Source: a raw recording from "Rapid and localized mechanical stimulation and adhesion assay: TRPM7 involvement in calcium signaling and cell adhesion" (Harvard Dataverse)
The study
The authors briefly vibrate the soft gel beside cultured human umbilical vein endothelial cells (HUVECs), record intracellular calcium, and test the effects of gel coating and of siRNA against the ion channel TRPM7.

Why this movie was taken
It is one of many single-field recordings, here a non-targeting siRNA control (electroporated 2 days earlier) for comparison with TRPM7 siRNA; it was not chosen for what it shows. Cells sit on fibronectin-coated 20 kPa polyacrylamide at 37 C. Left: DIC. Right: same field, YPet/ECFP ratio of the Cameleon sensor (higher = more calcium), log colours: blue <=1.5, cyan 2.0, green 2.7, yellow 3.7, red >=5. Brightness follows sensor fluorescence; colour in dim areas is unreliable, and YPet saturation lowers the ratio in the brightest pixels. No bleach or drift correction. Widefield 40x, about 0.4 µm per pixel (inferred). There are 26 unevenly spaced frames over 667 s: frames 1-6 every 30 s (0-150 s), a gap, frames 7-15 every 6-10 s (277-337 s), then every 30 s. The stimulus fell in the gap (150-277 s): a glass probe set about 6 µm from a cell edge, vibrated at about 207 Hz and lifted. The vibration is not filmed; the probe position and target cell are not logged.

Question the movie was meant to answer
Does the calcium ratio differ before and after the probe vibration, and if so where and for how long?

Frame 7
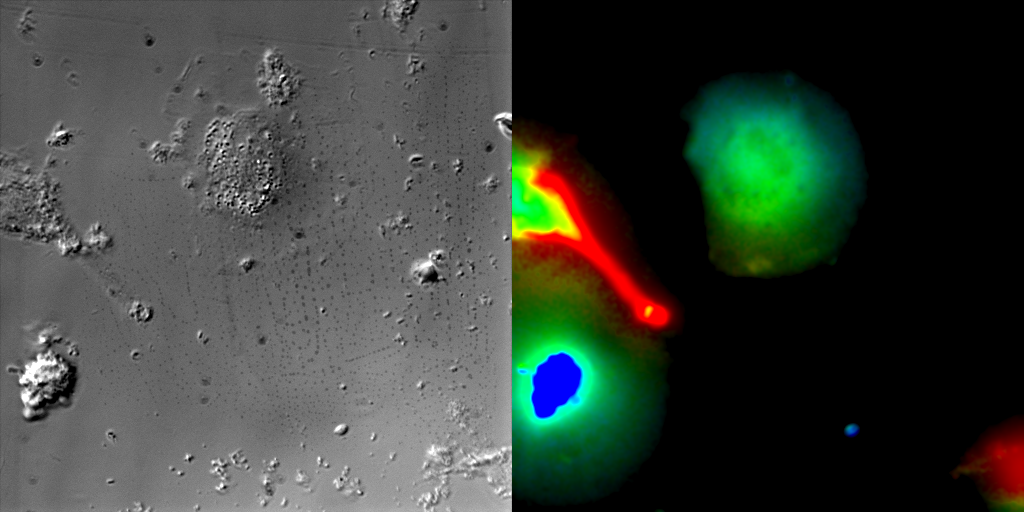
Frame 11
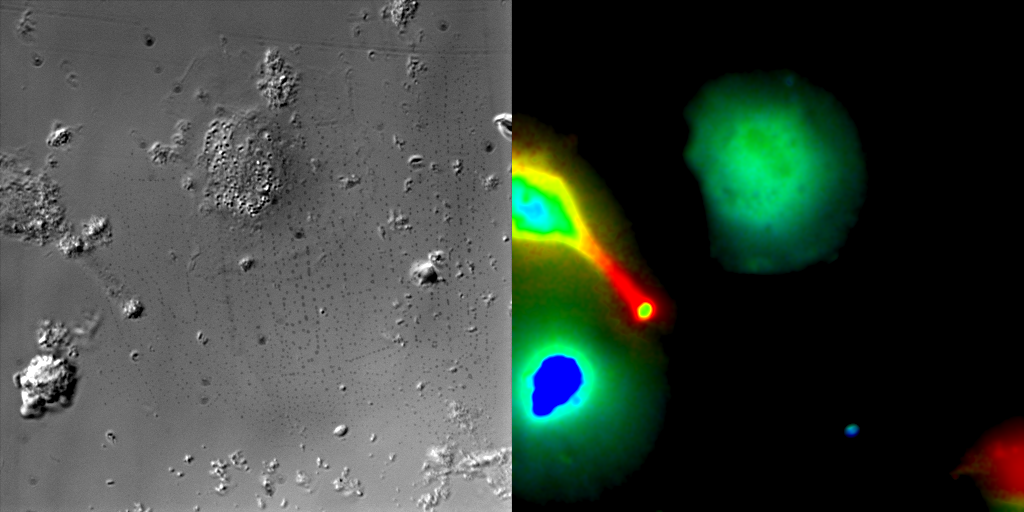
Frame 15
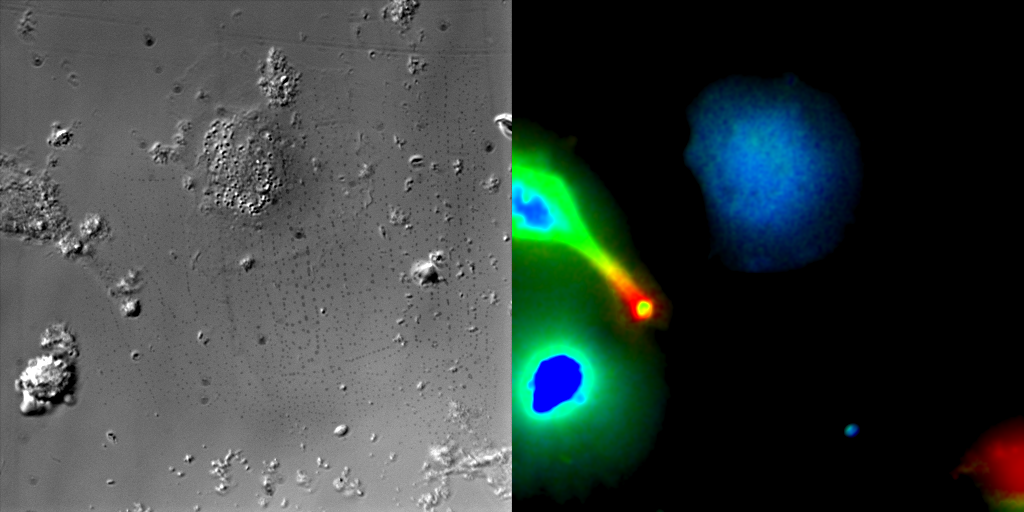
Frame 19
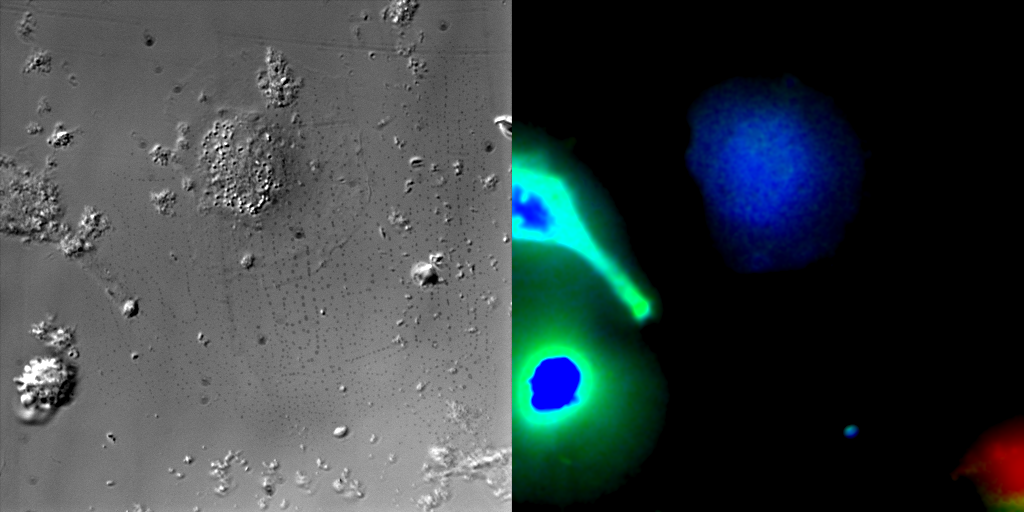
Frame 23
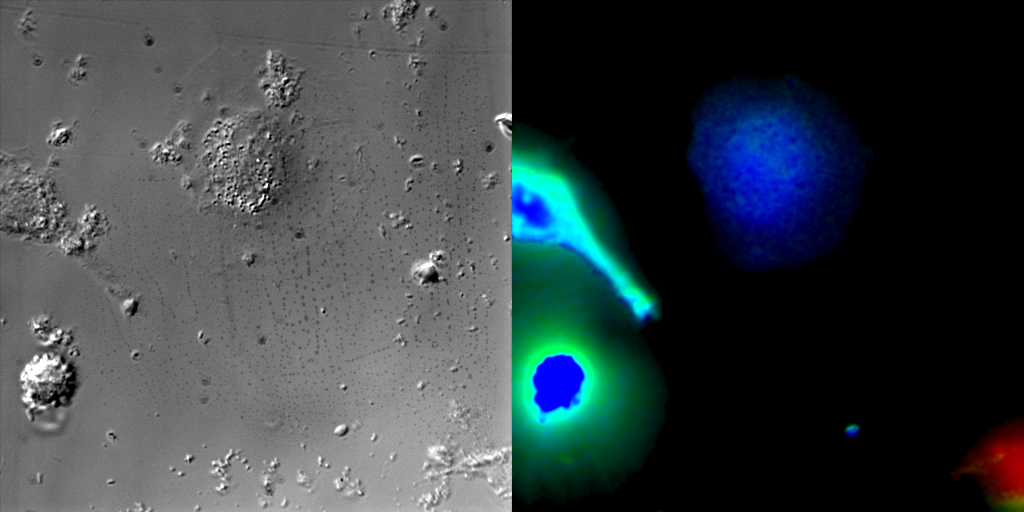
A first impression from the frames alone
The thinnest part of the cell is the last to clear calcium, and the high zone shrinks toward the tip. Seen: the body rim falls first, and the zone at 5 or more retreats along the process until only the bulb remains high. The bulb nears the body's ratio only around 457-487 s on the schedule. Known: a thin process has a high surface-to-volume ratio, so membrane pumps should clear it quickly, and diffusion over tens of micrometres should flatten a passive gradient well within minutes. Inference: a local source probably persisted at the tip (open channels, a resealing wound, local store release), or the bulb is short of ER or pumps, or its swelling cut its surface-to-volume ratio. The colour ceiling could exaggerate the lag if the tip simply peaked much higher, and core saturation hides the true values.

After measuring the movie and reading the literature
Calcium clears last at one retracted cell tip
In one endothelial cell, after the gel beside it was vibrated, calcium in the rounded, pulled-back tip of a long arm fell about 70 seconds later than at the base of the arm; why it did so cannot be decided from this recording.

The cause cannot be tested with this recording: peaks are clipped, the sensor is uncalibrated, calcium diffusion in this cell is unmeasured, and no leak dye or calcium removal was used. What follows is one cell, one arm, one stimulus.

During the unfilmed vibration, a long arm of a control HUVEC drew back and its end rounded into a bulb. At 283-290 s the arm sat at or near the top of the colour scale. Over the next three minutes calcium fell first at the base and last at the bulb. Using unsaturated pixels only, the arm is flat before (about 1.9) and at the end (about 2.0), yet at 337 s runs from 2.74 at the base to 4.82 near the tip. Ratio 4 is crossed in order at 8 of 8 positions, 299 s to 369 s, over about 34 um; the difference is 0.11 by 487 s. Smoothing is too fine to create this, and sensor saturation works against it. The last place is a bulb, not the thinnest part.

The delay is not a slower local decline. From 4 to 2.7 takes 44-62 s everywhere, 51 s at the tip, and the late time constant is shorter at the tip (55 s) than at the base (74 s). That goes a long way toward the first reader's own refuter: similar decay from different, hidden peaks.

A diffusion-and-pump model gives a conditional answer. If calcium spreads at 10-20 um2/s, as in several other cytoplasms, models without a source miss by 0.15-0.21 ratio units and a tip source fading over 35-55 s misses by 0.067-0.085. But nearly immobile calcium without a source misses by only 0.084-0.103, and weaker removal toward the tip by 0.078-0.110, though it needs a 6-fold or larger deficit. Source fits have more free parameters and work at any D from 5 to 40. I lean to a larger tip load with a fading source, at 40%.

No other movie opened has a retracted arm (0 of 5). Of three with clear responses, one partly resembles this, in 1 of its 3 stimuli, and even there the last corner was not the highest at first; two do not.

The source paper says responses are strongest near the probe but measures only a peak in one region. The nearest opened result is calcium decaying around a laser wound in MCF7 cells, over seconds. What remains new is the single case: a tip-high gradient lasting about three minutes in a retracted HUVEC arm.

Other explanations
1. Higher tip peak, same clearance, little effective diffusion (27%). For: matched fall times; clipped peaks; rms 0.084-0.103. Against: needs D about 0.2 um2/s or less; at D=5 rms is 0.13-0.20. D not measured here.
2. Weaker removal toward the tip (25%): fewer pumps or less ER, or rounding. For: rms 0.078-0.086 at D=5, near the source model's 0.070-0.083; rounding is seen. Against: removal must be 6-10 fold lower at D=5, about 30-40 fold at D=10, several hundred fold at D=20; late tau at the tip is not longer.
3. Bulb draining slowly through a neck: at D=10 a bulb factor of 6-15 only improves rms from 0.19-0.22 to 0.15-0.20; no narrow neck in brightness width. Unlikely alone.
4. Resealing wound, a form of the source explanation: HUVEC reseal within 30 s of laser wounding, MCF7 holes close in 5-7 s, while the fitted source still decays over 35-55 s from 306 s. No leak dye. Not excluded.
5. Optical or display effect (8%): flat profiles before and after, and a saturation bias of opposite sign, argue against.

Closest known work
Nearest opened: PMC7895973: laser wound in MCF7; calcium spreads from the wound, stays highest near it and decays after closure; diffusion-plus-pump model, D=27 um2/s, closure 5-7 s. Same: local load, then clearance with a gradient toward the source. Different: stimulus, cell, shape, seconds rather than minutes.
PMC3203865 (opened): same lab, HUVEC, gel vibration; 80% global and 20% local responses, time courses near, middle and far; needs external calcium. No clearance order or retracting process in the passages read.
PMC4422584 (opened): source; response strongest near the probe.
PMC10161044 (opened): HUVEC resealing within 30 s; no recovery gradient in passages read.
PMC1885971 (opened): diffusion and extrusion set spatial recovery in snail neurones; cites D of 10-20 um2/s elsewhere (its own fit is about 90).
PMC3531288 and PMC4107854: not opened.
Left as new: only the case itself, a roughly 3 min tip-high gradient in one retracted HUVEC process.

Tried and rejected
- Saturation as cause: wrong sign. Standing optical tip bias: flat before and after.
- Intrinsically slower fall at the tip: not seen at matched levels.
- Narrow neck, bulb reservoir or saturating pump alone at D 10-20: no-source fits stay poor.
- 'Thinnest part': it is a bulb.
- Firm claim for a tip source: withdrawn, since near-immobile calcium or weaker tip removal fits almost as well.
- General claim that the hardest-hit edge clears last: not supported; 1 partial and 2 contrary of 3 responding movies, and the late corner in the partial one was not the initial maximum.
- Searches for tip-high calcium after retraction or neurite cutting found nothing on point.

